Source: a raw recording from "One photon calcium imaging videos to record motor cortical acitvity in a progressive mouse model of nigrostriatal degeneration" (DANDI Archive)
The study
MitoPark mice, which gradually lose nigrostriatal dopamine neurons, and control mice are recorded repeatedly at several ages during a reach-to-grasp task, to follow motor cortical activity and skilled movement as striatal dopamine declines.

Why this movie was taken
It is one of many sessions in this longitudinal collection, not chosen for its content, and may be uneventful. It shows MitoPark mouse ncb1895 at the 20-week age point, freely moving. Primary motor cortex opposite the dominant paw, listed as layer 5 intratelencephalic neurons, is seen from the side through a prism lens with a head-mounted one-photon microscope. Virally delivered CaMKII-GCaMP6f brightens as calcium rises when a neuron fires. Left: fluorescence with out-of-focus glow; any blood vessels look dark. Right: local dF/F in the same field, with field-wide changes removed and each pixel's 25th percentile set to zero (-0.3% black, +4.1% white); active neurons flash as bright spots, but vessel edges can also show with motion or width changes. Recorded at 20 Hz, 7 raw frames averaged per movie frame (0.35 s); a 0-59.45 s excerpt of a longer session. Reach times and scale are not given. No motion or bleaching correction; orientation may be rotated or mirrored.

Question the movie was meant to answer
Which neurons in the field are active, when, and how is activity distributed across the field and over time at this age point?

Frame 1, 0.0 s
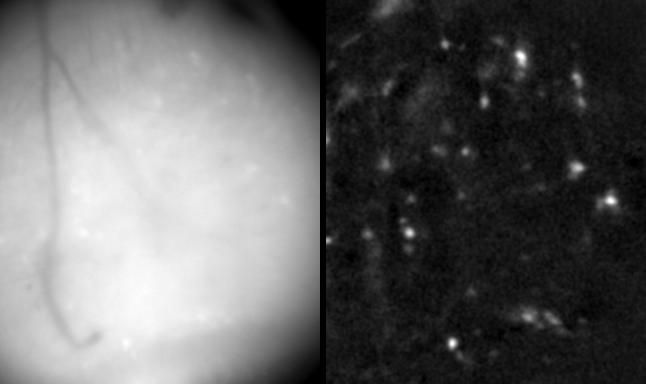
Excitatory neurons in the motor cortex of this MitoPark mouse are already firing sparsely at the start, with roughly a dozen or more compact, soma-sized spots raised above their own baseline in dF/F while most of the tissue stays near it. The recorded cells are listed as layer 5 intratelencephalic neurons, which send glutamatergic axons to other cortex and to striatum on both sides. Striatal dopamine normally tunes how spiny neurons respond to that input, and basal ganglia output returns to cortex through thalamus. In MitoPark mice, dopamine neurons lose Tfam and fail as their mitochondria falter; other work puts 20 weeks well into that decline, so the session asks how cortical firing looks when the loop is dopamine-poor.

Spikes open voltage-gated calcium channels, and GCaMP6f reports the calcium, fading over several hundred milliseconds, so each bright cell has probably fired recently, perhaps in a burst. The brightest cells are scattered, some in close pairs, away from the branching vessel that supplies this tissue; faint patches are probably deeper or out-of-focus cells and neuropil. Elongated streaks could be processes or tissue motion. One frame cannot show whether these cells fire together, or relate them to reaching.

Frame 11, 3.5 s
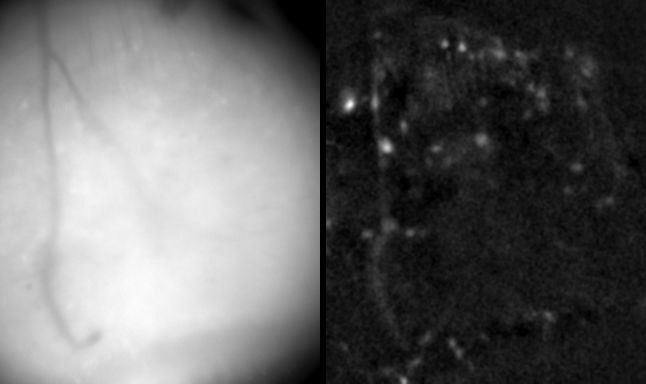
The active set of neurons turns over and thins within these few seconds: of about 19 cells firing at the start only about six are still active by 3.5 s, while about ten others have started, and strongly active ones fall from eight or so to two. Activity passes between scattered cells without the whole field rising together. The bright neurons far from the vessel dim gradually over about 1-3 s. That is slower than GCaMP6f usually decays after a single spike, so they were probably still firing at a falling rate, or clearing a large calcium load left by a burst.

Meanwhile, a neuron on the far side of the main vessel lights up by 1.7 s and stays bright, and another, against the vessel wall, rises from about 2.4 s. Their staggered onsets suggest different synaptic drive to each cell, though any link to movement is unknown.

The vessel's whole length also brightens, faintly from 0.3 s and more by 2.1 s. This probably reflects slight tissue motion or narrowing that lets more light through, not neuronal calcium; the round cell beside it stands out well above that line.

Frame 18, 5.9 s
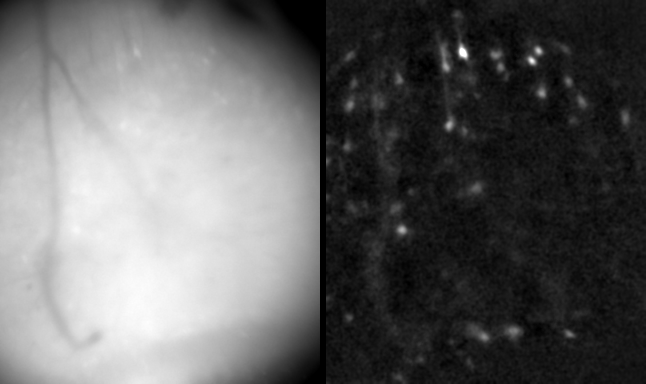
Firing sinks into a brief lull and then regroups in a new set of neurons. At 4.2 s only a handful of cells remain active, among them the cell against the vessel wall, which is nearly back to baseline by 4.9 s, and its neighbour across the vessel, which fades more gradually. By 4.9 s a neuron in the upper band that was already moderately active has brightened strongly, along with a close pair nearby; all three stay bright to 5.9 s, suggesting sustained firing or repeated bursts. So many cells falling quiet together probably reflects a loss of shared excitatory drive.

The clearest anatomy comes from a neuron deeper in the field. From 5.2 s its soma and a thin, straight process brighten together, and the process runs roughly parallel to the main vessel. It is probably a pyramidal cell's apical dendrite, its calcium raised by back-propagating spikes or local dendritic entry, though a small vessel edge could contribute. The adjacent neuron dims as this one rises, so even close neighbours are not locked together.

The main vessel flips from bright to partly dark at 4.2 s as the tissue shifts sideways, but by less than a tenth of a soma width, too little to create the lull.

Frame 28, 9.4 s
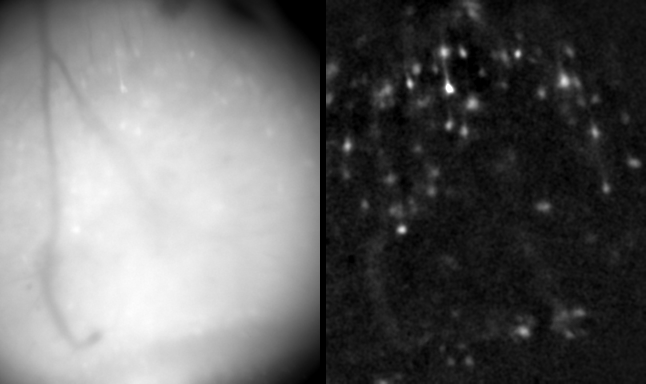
Firing recurs in some neurons while new ones join, so by 9.4 s more cells are active, mainly in the upper band and between the vessel branches. The deeper neuron with the process dims at 6.6-7.0 s, then brightens again by 7.7 s; its close neighbour follows by 8.4 s, and both fade by 9.4 s. A bright cell beside the main vessel also dims and returns, suggesting separate bursts, while the brightest upper-band neuron stays high until about 8.7 s, then falls.

By 9.4 s a neuron in line above the deeper one, faint since 7.7 s, becomes the brightest. Its soma and process also show in raw fluorescence, supporting true calcium entry. The process I assigned to the deeper cell may therefore include this cell's dendrite. Such aligned dendrites would fit pyramidal cells extending toward the pia.

The vessel's brief brightening at 8.4-8.7 s probably reflects motion, but these cells rise and fall on different schedules. No reach times are available to link this increase to movement.

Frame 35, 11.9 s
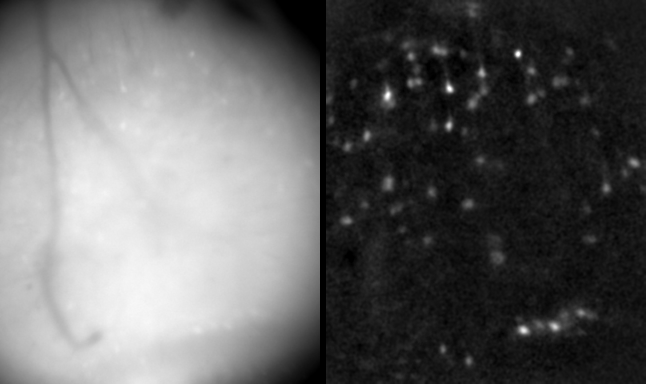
Firing continues to pass from cell to cell, with one exception: a row of neighbours now becomes active together. The upper neuron with the process stays bright until about 10.5 s, then soma and process fade together over more than a second, probably as a burst winds down. The deeper neuron aligned with it, faint at 10.5 s, is bright by 11.2 s with its own short process pointing the same way. This supports two separate pyramidal cells with parallel apical dendrites.

Nearer the vessel fork, a diffuse patch fades and a compact cell emerges there by 11.9 s, while an upper-band neuron stays very bright from 9.8 s, suggesting sustained firing.

Along the deep border, one cell is already active; by 11.2 s several spots beside it have joined and persist. Matching raw puncta suggest locally shared input, but a shift of that tissue edge could contribute. The main vessel changes little, so motion is a weak explanation for the turnover elsewhere.

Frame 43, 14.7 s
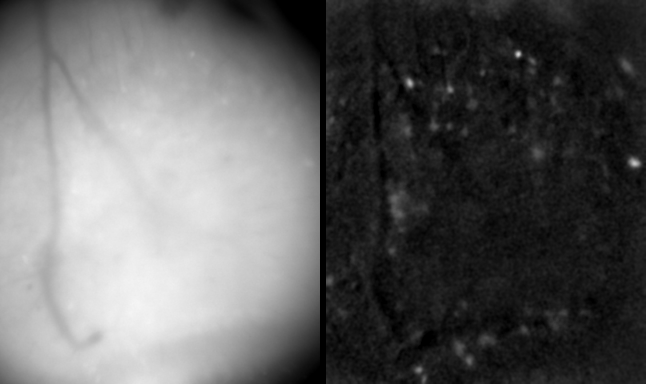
Firing thins out across the field: many neurons bright at 11.9 s fade over the next two seconds, and few strong ones remain by 14.7 s. This probably reflects weaker shared excitatory drive, perhaps a change in behaviour, which cannot be checked here.

The decline is not uniform. Beside the deeper aligned neuron, a neighbour flares by 12.9 s, shows its own process parallel to the others, and fades by 14.3 s, adding a third likely pyramidal cell with this orientation. Another neuron near the vessel fork lights up by 14.3 s. The very bright upper-band cell stays high, now for about 5 s, and a cell far from the vessel brightens and persists, fitting repeated spiking.

The deep-border row fades steadily from 11.9 to 13.3 s, as expected if its cells stop firing and clear calcium; sideways tissue movement is far too small to account for it, though a focus change cannot be excluded. The vessel's sudden darkening at 14.7 s is probably such a small shift. The diffuse glow beside it was already growing at 14.3 s and is not produced by the shift, so it is probably neuropil or out-of-focus cells becoming active as the field quiets.

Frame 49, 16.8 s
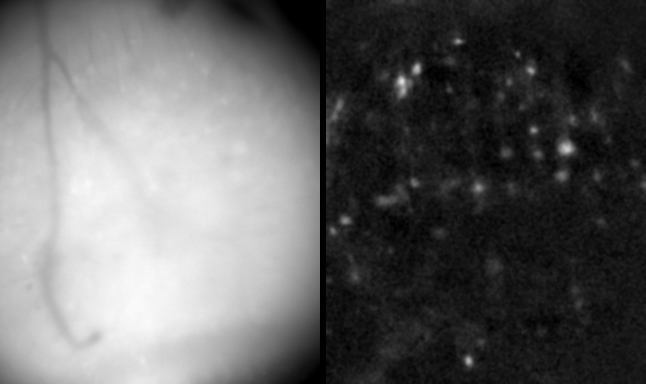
Firing rebounds in a new set of neurons, ending the lull, mainly in the upper and middle bands, while much of the deeper tissue stays quiet. Near the vessel fork, a cell beside the already active one rises from 15.0 s and peaks around 15.7-16.1 s; a faint straight process above it, clearest at 15.4-15.7 s, may be its apical dendrite. Another neighbour joins by 16.4 s. Farther from the vessel, a loose cluster emerges from 15.7 s and strengthens through 16.8 s, with a mid-band cell following. These closely timed but staggered onsets suggest a shared rise in excitatory drive, with each cell reaching threshold separately.

The long-active upper-band neuron and the cell far from the vessel fade over 1-2 s, as expected if firing stops and calcium is cleared.

The vessel's dark outline disappears by about 15.7 s, yet the glow beside it peaks at 15.0 s and then decays slowly while changing shape, which fits neuropil and out-of-focus cells handing on activity. One deep-border neuron also stays bright as its row fades, supporting real firing there.

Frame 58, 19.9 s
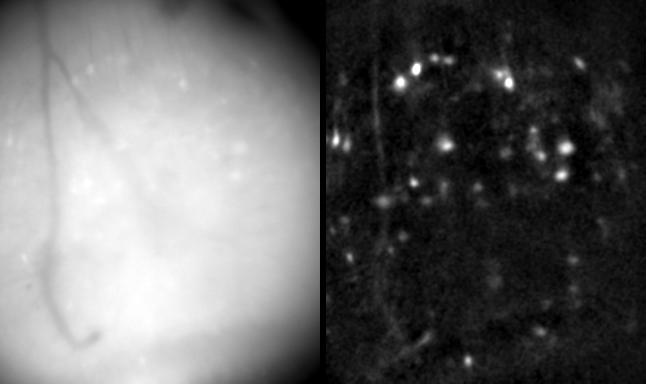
The rebound grows into stronger, longer firing concentrated in the upper and middle bands. In the upper band, two neurons already active just beyond the vessel's side branch persist and reach their brightest by 19.6-19.9 s, as two cells beside them become active in sequence. Farther along, one cell of a pair rises from about 17.8 s and its partner overtakes it by 19.9 s. Matching raw spots support real calcium entry, and the staggered recruitment suggests overlapping excitatory input with different thresholds or timing.

Turnover continues in the middle band. One neuron peaks around 17.5-18.2 s and fades over 1-2 s as another above it appears by 18.9 s and strengthens. Two neighbours far from the vessel stay bright together, probably through repeated spiking, as does the deep-border cell. Across the main vessel, a cell brightens, dims by 18.9 s and returns at 19.9 s.

The vessel outline brightens only at 19.6-19.9 s, so motion may sharpen this final change but cannot explain the earlier build-up.

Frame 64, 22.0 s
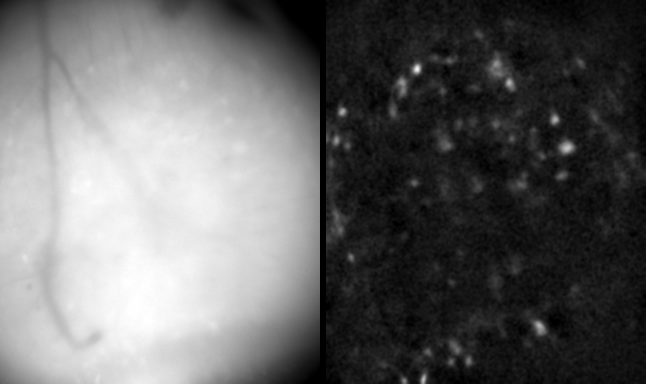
The rebound winds down: most upper- and middle-band neurons dim together from about 20.3 s, over 1-2 s. This overlapping decline probably reflects the loss of shared excitatory drive, with calcium being cleared as firing stops. The middle-band neuron near the centre fades steadily, as do the upper-band pair. One neuron just beyond the side branch and one far from the vessel outlast their neighbours, suggesting continued spiking in those cells.

Recruitment does not stop. Across the main vessel, a neuron rises by 20.6-21.0 s and persists as the others fade, and another far from the vessel emerges from about 21.3 s.

Along the deep border, the previously bright cell weakens by 21.3 s, then several neighbours appear from 21.7 s and a cell farther along brightens. Matching raw puncta favour real firing, perhaps from local shared input. Sideways tissue movement at this moment is only a few per cent of a soma width, so it is an unlikely cause, although a slight change of focus could still exaggerate the shared onset.

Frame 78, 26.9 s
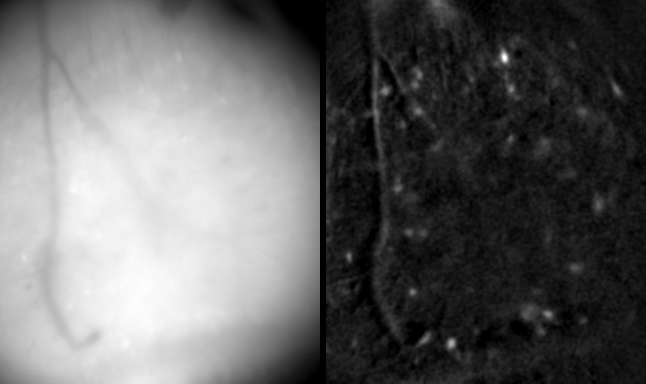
Firing surges again in the upper and middle bands, then thins out, a second rebound and lull within about 10 s. A diffuse middle-band glow at 22.7 s gives way to a tight cluster of compact neurons by 24.5 s, which fades by 26.2 s. The glow was probably neuropil or out-of-focus cells, and the cluster suggests locally shared drive. It is clearest when the vessel outline is absent, so motion is an unlikely cause.

In the upper band, one neuron of a pair stays bright from 23.8 to 25.2 s, then fades as a third cell nearby takes over by 26.2 s. At the far margin, a soma with a tapering process is bright by 25.2 s and still visible at 26.9 s, probably a neuron with a calcium-loaded dendrite.

The deep-border row thins, but one cell lights up by 25.2 s and persists, with a matching raw spot. Vessel brightening at 23.8 and 26.9 s probably marks motion, yet the lull began before the second episode.

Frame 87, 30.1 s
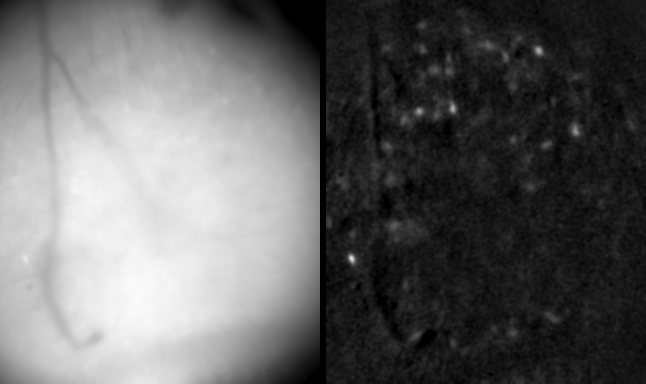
Firing stays low and sinks into one of the deepest lulls so far: only about a dozen to fifteen neurons are active from 26.9 to 29.4 s, and by 30.1 s roughly half of those remain. Small local groups still take turns. Just beyond the side branch, a diffuse glow appears by 28.0 s, resolves into compact neurons by 28.7 s, and spreads to deeper neighbours by 29.4 s before weakening. This staggered local recruitment probably reflects shared excitatory input too weak to spread across the field, with neuropil or out-of-focus cells adding the glow. A neuron at the branch dims at 28.0 s and then flares again, suggesting a second burst.

Handover continues elsewhere. The brightest upper-band cell fades after 27.3 s as a neighbour takes over by 28.7 s and stays bright. A mid-band neuron builds from 27.3 to 28.7 s and decays over the next second or more, while another farther out rises by 29.4 s. Across the main vessel, a neuron stays strong from 28.0 s with a matching raw spot, probably spiking repeatedly.

The deep-border cells thin out. The vessel turns from bright to dark by 30.1 s, probably through a small tissue shift, but that shift is under a tenth of a soma width and cannot account for the quiet.

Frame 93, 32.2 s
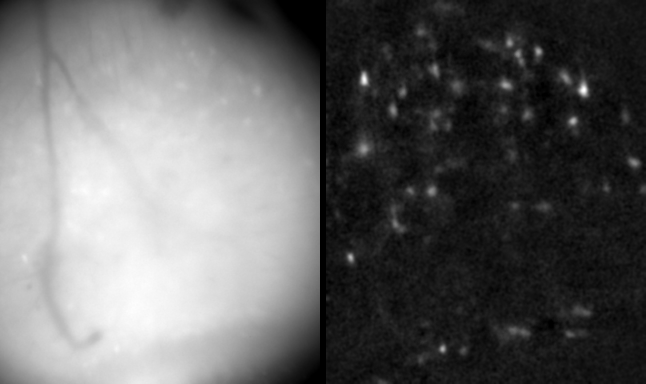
Firing recovers from the lull and builds into a broader bout as successive neurons join, from about six active cells at 30.1 s to about 20 at 32.2 s. Between the vessel branches, one neuron rises from 30.4 s, peaks near 31.1 s and decays over the next second. A neuron beyond the side branch peaks at about 31.5 s with a thin process toward the upper edge, probably another apical dendrite. Across the main vessel, one cell climbs from 31.5 s to become among the brightest at 32.2 s, and a more diffuse one below it also strengthens. These offset peaks suggest shared excitation reaching cells with different inputs or thresholds.

At the outer upper band, neighbours brighten from 30.4-30.8 s, and one overtakes the other by 31.8 s, with matching raw puncta. The previously brightest upper-band cell fades only after about 31.5 s, while the cell across the lower vessel dims but persists.

Middle-band and deep-border cells join by 31.8-32.2 s. The deep border's elongated patches could partly reflect motion, but the vessel outline has largely vanished by 32.2 s while the new upper-band cells remain bright.

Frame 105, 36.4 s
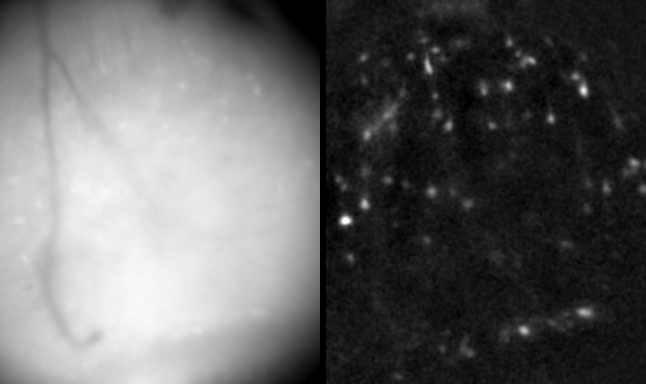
The broad bout continues as firing is handed between cells, rather than collapsing into another lull. Across the main vessel, the neuron that was among the brightest fades by about 34.3 s. A cell deeper on that side appears at 33.6 s, brightens by 34.3 s, dims at 35.7 s and flares strongly at 36.4 s, with a matching raw spot, suggesting two bursts. The outer upper-band neuron stays bright throughout, probably by repeated spiking.

Beyond the side branch, a tight cluster peaks at 34.3 s and fades as an upper-band neuron lights up by 35.0 s. Its tapered soma extends a thin process toward the upper edge, probably another apical dendrite. Near the vessel fork, a diffuse glow at 35.7 s becomes an oblique streak by 36.4 s. It crosses the vessel direction, so it is probably neuropil or an out-of-focus process, though motion remains possible.

Along the deep border, elongated patches give way to two compact, persistent cells by 34.3 s. Raw puncta support real firing, but a tissue shift may have sharpened them.

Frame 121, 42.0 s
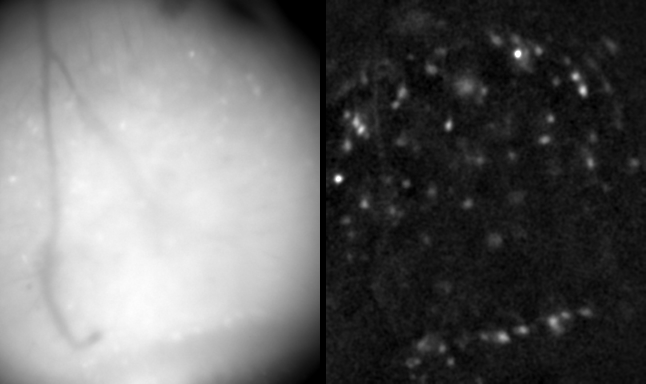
Firing keeps passing between cells, and the broad bout holds through 42.0 s without a lull. The oblique streak near the fork breaks into compact cells by 37.4 s, then its glow fades while one cell stays bright. The streak was therefore probably neuropil or out-of-focus processes among active neurons.

The clearest new burst comes from a mid-band neuron that rises by 38.1 s and peaks near 39.2 s with a matching raw spot. A long thin process from its soma toward the upper band appears with it, probably an apical dendrite; the soma fades over 1-2 s. Nearby, a tapered cell dims at 39.2 s and brightens again with its process by 40.2 s, suggesting two bursts.

Across the main vessel, the brightest cell decays as another takes over by 40.9 s, and a tight cluster persists from 39.2 s. The deep-border row fills in gradually, with raw puncta; this favours real recruitment over one abrupt tissue shift, though motion may still contribute.

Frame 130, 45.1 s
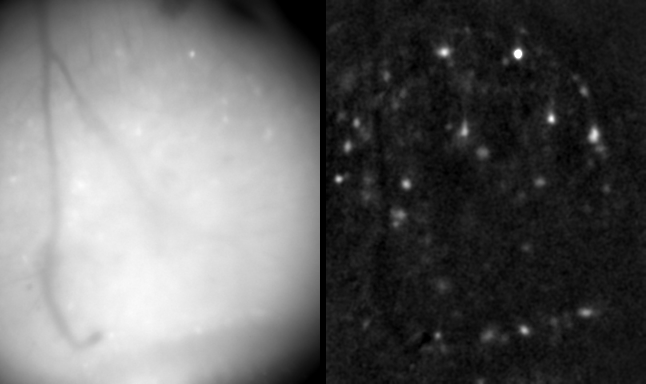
The broad bout narrows into fewer but strongly active neurons, as many weaker cells and much of the deep-border row fade by 44.8 s. This probably reflects falling shared drive, while selected cells still receive enough excitation to burst.

Across the main vessel, a neuron and its straight process flare together by 42.7 s; a close neighbour peaks slightly later, and both decay from about 43.4 s, over 1-2 s. The process points toward the upper edge, like the earlier probable apical dendrites. A mid-band neuron then appears by 44.8 s with its own parallel process, after a compact cell beside it has faded. Farther out, another neuron brightens from 44.1 s.

The brightest upper-band cell never drops, suggesting sustained spiking, while an upper-band neighbour builds from 43.0 s. The vessel darkens abruptly at 43.0 s with a glow along one side, favouring a tissue shift or width change, but the first flare precedes it and the mid-band burst follows its fading.

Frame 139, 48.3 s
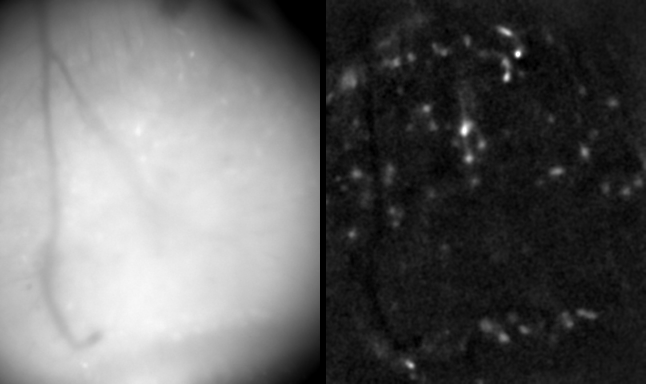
Activity dips, then recovers around a small mid-band group and more widely: about 13-14 neurons are active at 46.2-46.9 s and about 23 by 48.3 s. The neuron with the parallel process stays active as many neighbours weaken by 46.2 s, then flares by 46.9 s with a bright raw spot and remains strong at 48.3 s, suggesting renewed bursting. A neighbour just deeper rises by 47.2 s, and another is clear by 48.3 s. Faint parallel strands above them, broader by the end, probably include more than one apical dendrite. This staggered recruitment fits shared local excitation.

The long-active upper-band neuron finally weakens by 48.3 s in both views, probably as its spiking slows. Beside it, streaks and beaded spots appear by 46.9 s and strengthen, possibly dendrites or overlapping cells.

Another upper-band neuron, round and bright until 46.2 s, fades while a slender, tapered body lights up against it by 46.9 s, so the two together form a crescent. This is probably a second neuron or a dendrite taking over as the first winds down. The deep-border row also refills between 46.5 and 47.2 s. The dark vessel outline disappears at 46.9 s, so the tissue moves slightly, but by only a few per cent of a soma width; a focus change remains possible.

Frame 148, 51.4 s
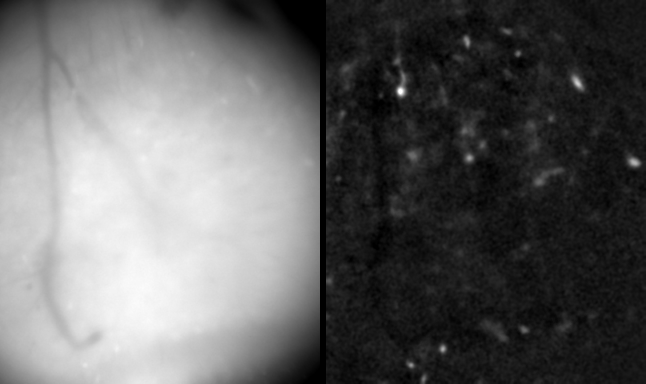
The small mid-band group hands firing from cell to cell, then winds down as the wider field quiets. The first neuron stays bright to 49.3 s while its side neighbour flares at 49.0-49.3 s. The deeper one, dim then, peaks at 50.4 s with a thin process running up past the first soma. Their offset peaks suggest shared or local excitation with separate burst timing, and the process supports overlapping apical dendrites among the earlier strands.

Some cells escape the decline. Beside the side branch, a neuron in a cluster visible from 49.0 s flares by 51.1 s with a curved process toward the upper edge; a raw spot supports firing, though the vessel edge may add to the curve. A tapered outer upper-band neuron and a far-margin cell stay bright from about 49.7-50.4 s, probably spiking repeatedly.

The deep-border row fades gradually as a compact cell appears near the vessel's end. The sharp vessel darkening at 50.4 s suggests motion, but the mid-band handover started before it.

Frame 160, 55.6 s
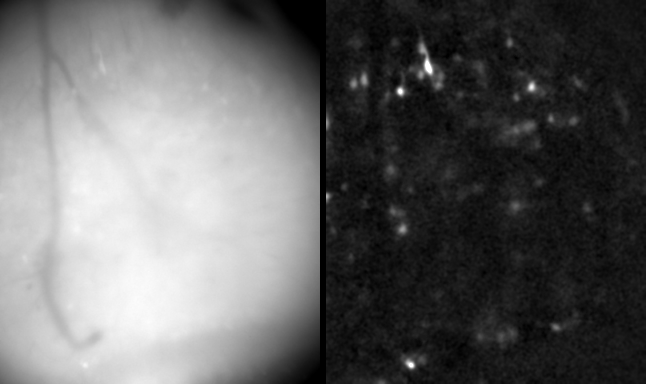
Firing falls to another lull, with only about ten neurons active from 51.8 to 53.9 s, and then regroups around a local upper-band cluster beside the side branch. The neuron with the curved process dims by 53.5 s and flares again by 54.9 s, suggesting a second burst; a fainter process returns with it, favouring a real dendrite over vessel edge alone. Its neighbours light up from 52.1 s, and one stays bright through 54.2 s. A tapered cell then appears by 54.9 s and becomes the brightest by 55.6 s, with its soma and probable apical dendrite also visible in raw fluorescence. This stepwise recruitment fits shared excitation or local coupling.

In the middle band, one neuron peaks near 52.8 s and another near 54.2 s, each then fading, while the outer upper-band and far-margin cells wind down. A pair across the main vessel joins by 54.9-55.6 s.

The deep-border row thins, but a cell near the vessel's end strengthens by 55.6 s with a raw spot. Vessel darkening at 54.2 s suggests motion, yet the cluster formed earlier and outlasts it.

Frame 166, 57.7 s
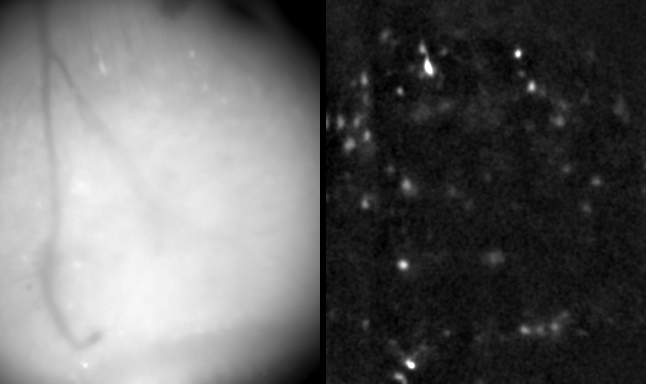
Firing spreads from the upper-band cluster to a group across the main vessel, while the cluster's tapered neuron reaches the peak of its burst and starts to decline. Its soma and probable apical dendrite peak together at about 56.3-56.7 s, when the soma stands about 9% above its surroundings, and both then fall: by 57.7 s the dendrite is below half its peak and the soma at about 70%. The soma still looks fully bright because its signal exceeds the display range. A shared peak fits spikes invading the dendrite from the soma; in layer 5 cells of visual cortex too, apical signals are strongly coupled to the soma (PMC6974354). The dendrite's quicker fall probably reflects faster calcium clearance from a thin process, though out-of-focus light could also slow the soma's apparent decay. The neighbour beside it fades steadily.

Across the vessel, one neuron rises from 56.0 s and peaks by 56.7 s, with a faint straight process above it. Several cells nearer the upper band then join by 57.0-57.7 s, fitting staggered recruitment by shared input. Between the vessel branches, one neuron dims as its close neighbour brightens from 56.3 s; deeper, a pair fades before a compact cell lights up, with a matching raw spot. In the outer upper band, a cell peaks near 56.7 s, and the upper-band neuron that fired for many seconds earlier flares again by 57.7 s.

The deep-border row re-forms as compact spots by 57.4 s. Vessel darkening at 57.0-57.4 s suggests slight motion, but most handovers began earlier.

